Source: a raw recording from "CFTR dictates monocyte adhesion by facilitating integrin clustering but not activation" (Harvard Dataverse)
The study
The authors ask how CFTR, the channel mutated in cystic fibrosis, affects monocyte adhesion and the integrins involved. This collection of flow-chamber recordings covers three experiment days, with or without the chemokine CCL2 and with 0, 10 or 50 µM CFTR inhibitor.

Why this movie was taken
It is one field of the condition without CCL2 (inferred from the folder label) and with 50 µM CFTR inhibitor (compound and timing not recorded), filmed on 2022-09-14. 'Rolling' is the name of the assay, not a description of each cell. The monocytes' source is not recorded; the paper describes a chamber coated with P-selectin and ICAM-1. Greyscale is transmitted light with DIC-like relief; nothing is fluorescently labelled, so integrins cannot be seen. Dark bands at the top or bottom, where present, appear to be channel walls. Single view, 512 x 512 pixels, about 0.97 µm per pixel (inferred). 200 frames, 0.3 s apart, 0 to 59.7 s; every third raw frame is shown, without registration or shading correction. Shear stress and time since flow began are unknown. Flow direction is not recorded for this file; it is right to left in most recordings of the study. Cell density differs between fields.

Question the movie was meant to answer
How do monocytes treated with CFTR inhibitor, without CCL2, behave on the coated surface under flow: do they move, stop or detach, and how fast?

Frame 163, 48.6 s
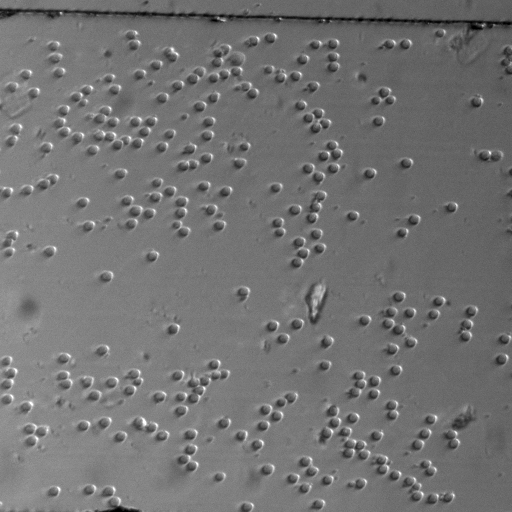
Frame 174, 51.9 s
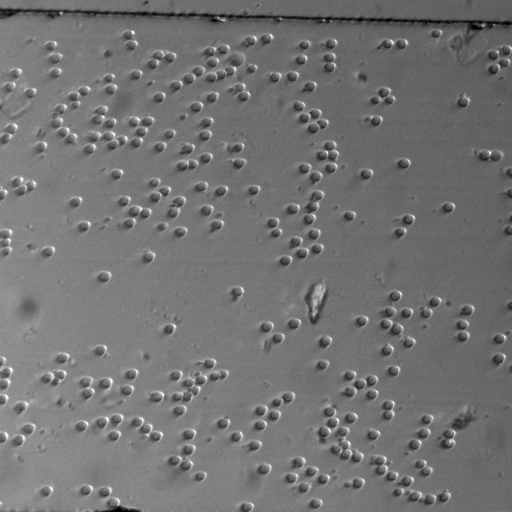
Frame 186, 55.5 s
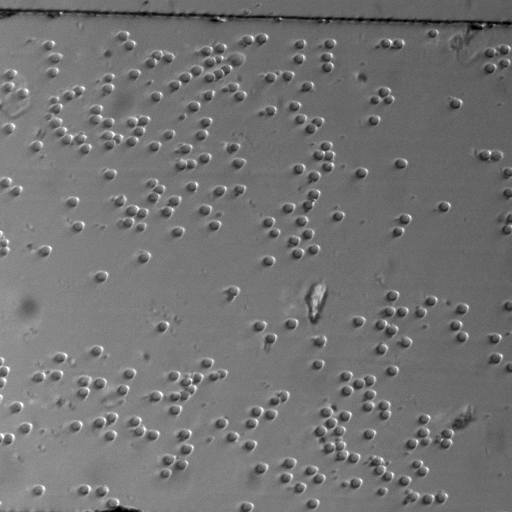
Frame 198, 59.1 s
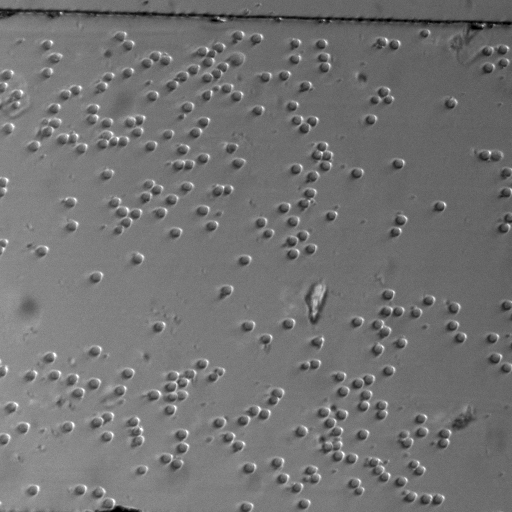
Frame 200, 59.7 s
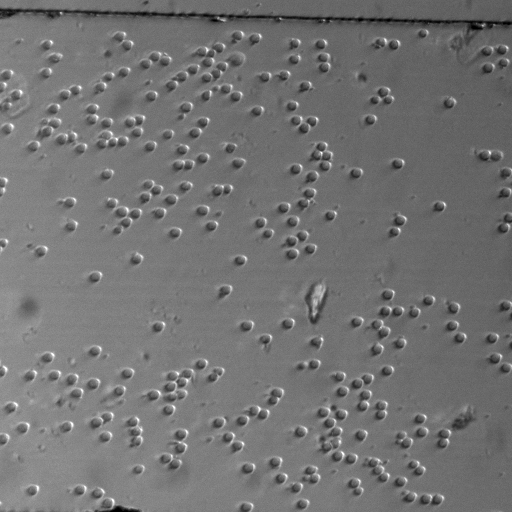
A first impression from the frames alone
One small body may be handed from roller to roller: a brief contact, release, then capture by the next cell downstream. Frames: at 56.1 s a small body touches the downstream side of a roller that stands alone at 55.5 s and again by 57.9 s. By 57.6-57.9 s a similar small body sits on the downstream side of another roller about 70 µm ahead, almost exactly in line with the flow. Note 19 treats the second contact as a fresh capture, and the first contact is not in the notes. Inference: both may be the same body, released after a short tether and caught again (roughly 40-50 µm/s between them). By 59.7 s it separates and blurs again. If real, rolling cells act as relay stations for weakly adhesive cells, and counts of independent captures would be too high. Leukocyte-leukocyte tethering is established, but a visible relay along one streamline is less often shown. Identity is not proven.

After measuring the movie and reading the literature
Small cell hops from one roller to next
In one event, a small cell held for about a second against a rolling blood cell broke free and, by the next recorded frame, what is very probably the same cell was stopped against another rolling cell about 68 micrometres downstream.

Two limits come first. The decisive test of identity, following the body through the full-rate raw film, could not be run, because only every third frame is available. And four of the five other movies gave no excess of such hand-overs: 1 of 178 host-side losses against 1.21 expected by chance.

White blood cells rolling on a selectin surface can catch other cells from the flow. Here one small body was very probably caught twice, by two rollers in a row. It lay against the downstream side of one roller in frames 187-191. Frame 192 caught the release: a faint image at the resting place and a smear about 40 px long pointing down the lane. In frame 193 the first roller was bare and a body of similar size and darkness lay against the next roller, about 70 px downstream and within about 1 px of the same line. The last 30 px of flight fall between frames. The first reader's speed of 40-50 um/s is wrong; at least about 215 um/s is needed.

Coincidence is a poor rival for this event. No other arrivals were found in that window of the lane, and the movie had 3 such pairs of 50 losses against 0.26 in time-shifted data. I adjusted the detector until it found the target; without the target the count is 2, reached by 4 of 112 shifts. Over six movies there were 9 pairs of 350 against 3.34, the excess coming from this field and one dense field (5 of 122 against 1.87). An earlier detector gave no clear pooled excess. So relays, if general, concern a few per cent of losses; they do not show that capture counts are materially too high. No link to CFTR inhibition or CCL2 was tested.

What holds the body is untested. Arrivals favour the downstream side of cells overall (386 of 743 against 330 expected) and not the upstream side (313 against 323), but two of six movies show no preference. Adhesion to the host and shelter behind it would both give this. On both hosts the body drifted faster than its host, so the floor may share the load.

The dataset record does not mention the event; the paper could not be opened. The nearest opened work, PMC5437312, describes flowing neutrophils captured by rolling ones, then passed to the floor; monocytes do this too (PMC6527602). What remains is one well-recorded example of that known step twice in series.

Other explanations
1. Two bodies, coincident release and capture (about 0.07). For: final flight unseen; streaks of other bodies are common. Against: directed smear, 1 px lane match, next-frame timing, 0.26 such pairs expected by chance in the movie.
2. Same body, but the coated floor holds it and hosts only slow or shelter it (about 0.35 as mechanism). For: on both hosts it moves faster than its host; two of six movies show no preference for landing behind cells. Against: both stops are flush against a roller's downstream side; overall lee-side excess 386 against 330, which a sheltering effect could also give.
3. Fragment or bleb of host 1 (about 0.03). Against: host 1 is bare before and after with an unchanged core.
4. Artefact (about 0.01). No duplicated frames, steady brightness. Every third raw frame is shown, so the excerpt removes the end of the flight and could hide an exchange of bodies; exposure blur creates the smear from a moving body but not a stationary body on host 2. No projection or averaging is involved; my median subtraction is not the source, since both contacts and the smear appear in raw frames.

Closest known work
Nearest: PMC5437312 (opened): flowing neutrophils tether to and roll on neutrophils already rolling on P- or E-selectin, through L-selectin-PSGL-1, then transfer to the chamber floor. Same: capture by rollers on a selectin surface. Differs: neutrophils; transfer to the floor, not to a second roller.
PMC6527602 (opened): review; monocytes show secondary tethering and rolling on adherent leukocytes through L-selectin/PSGL-1. Same cell type and step; no two-host sequence in passages read.
PMC8113856 (opened): review of secondary capture by rolling or arrested neutrophils; no relay in passages read.
PMC4474963 (opened): single-neutrophil tethering simulation; cites hydrodynamic recruitment (King and Hammer 2001, PMC64959, not open).
PMC4928115 (abstract only): tether breakage gives microjumps of rolling neutrophils; no second host.
Left as new: one near-directly recorded release and recapture between two rollers.

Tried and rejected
Rejected: the reader's 40-50 um/s. First detector's excess at 60-100 px in main (6 against 0.11) was one cluster jump counted many times, and it missed the target. The second detector also missed the target departure; pooled host-side pairs at 40-120 px were 11 against 8.36 (24% of shifts reach it), no clear excess. The third, de-duplicated detector finds the target, but was adjusted for that purpose. Without the target, main has 2 against 0.26; 4 of 112 shifts reach 2. One of these two (frames 57-59) is 6 px off line and less certain; frames 113-114 show a full-size cell and convince by eye. n3 frames 105-106 are ambiguous. Could not be run: following the body in the full-rate raw frames (not available); blocking or labelling of adhesion molecules.

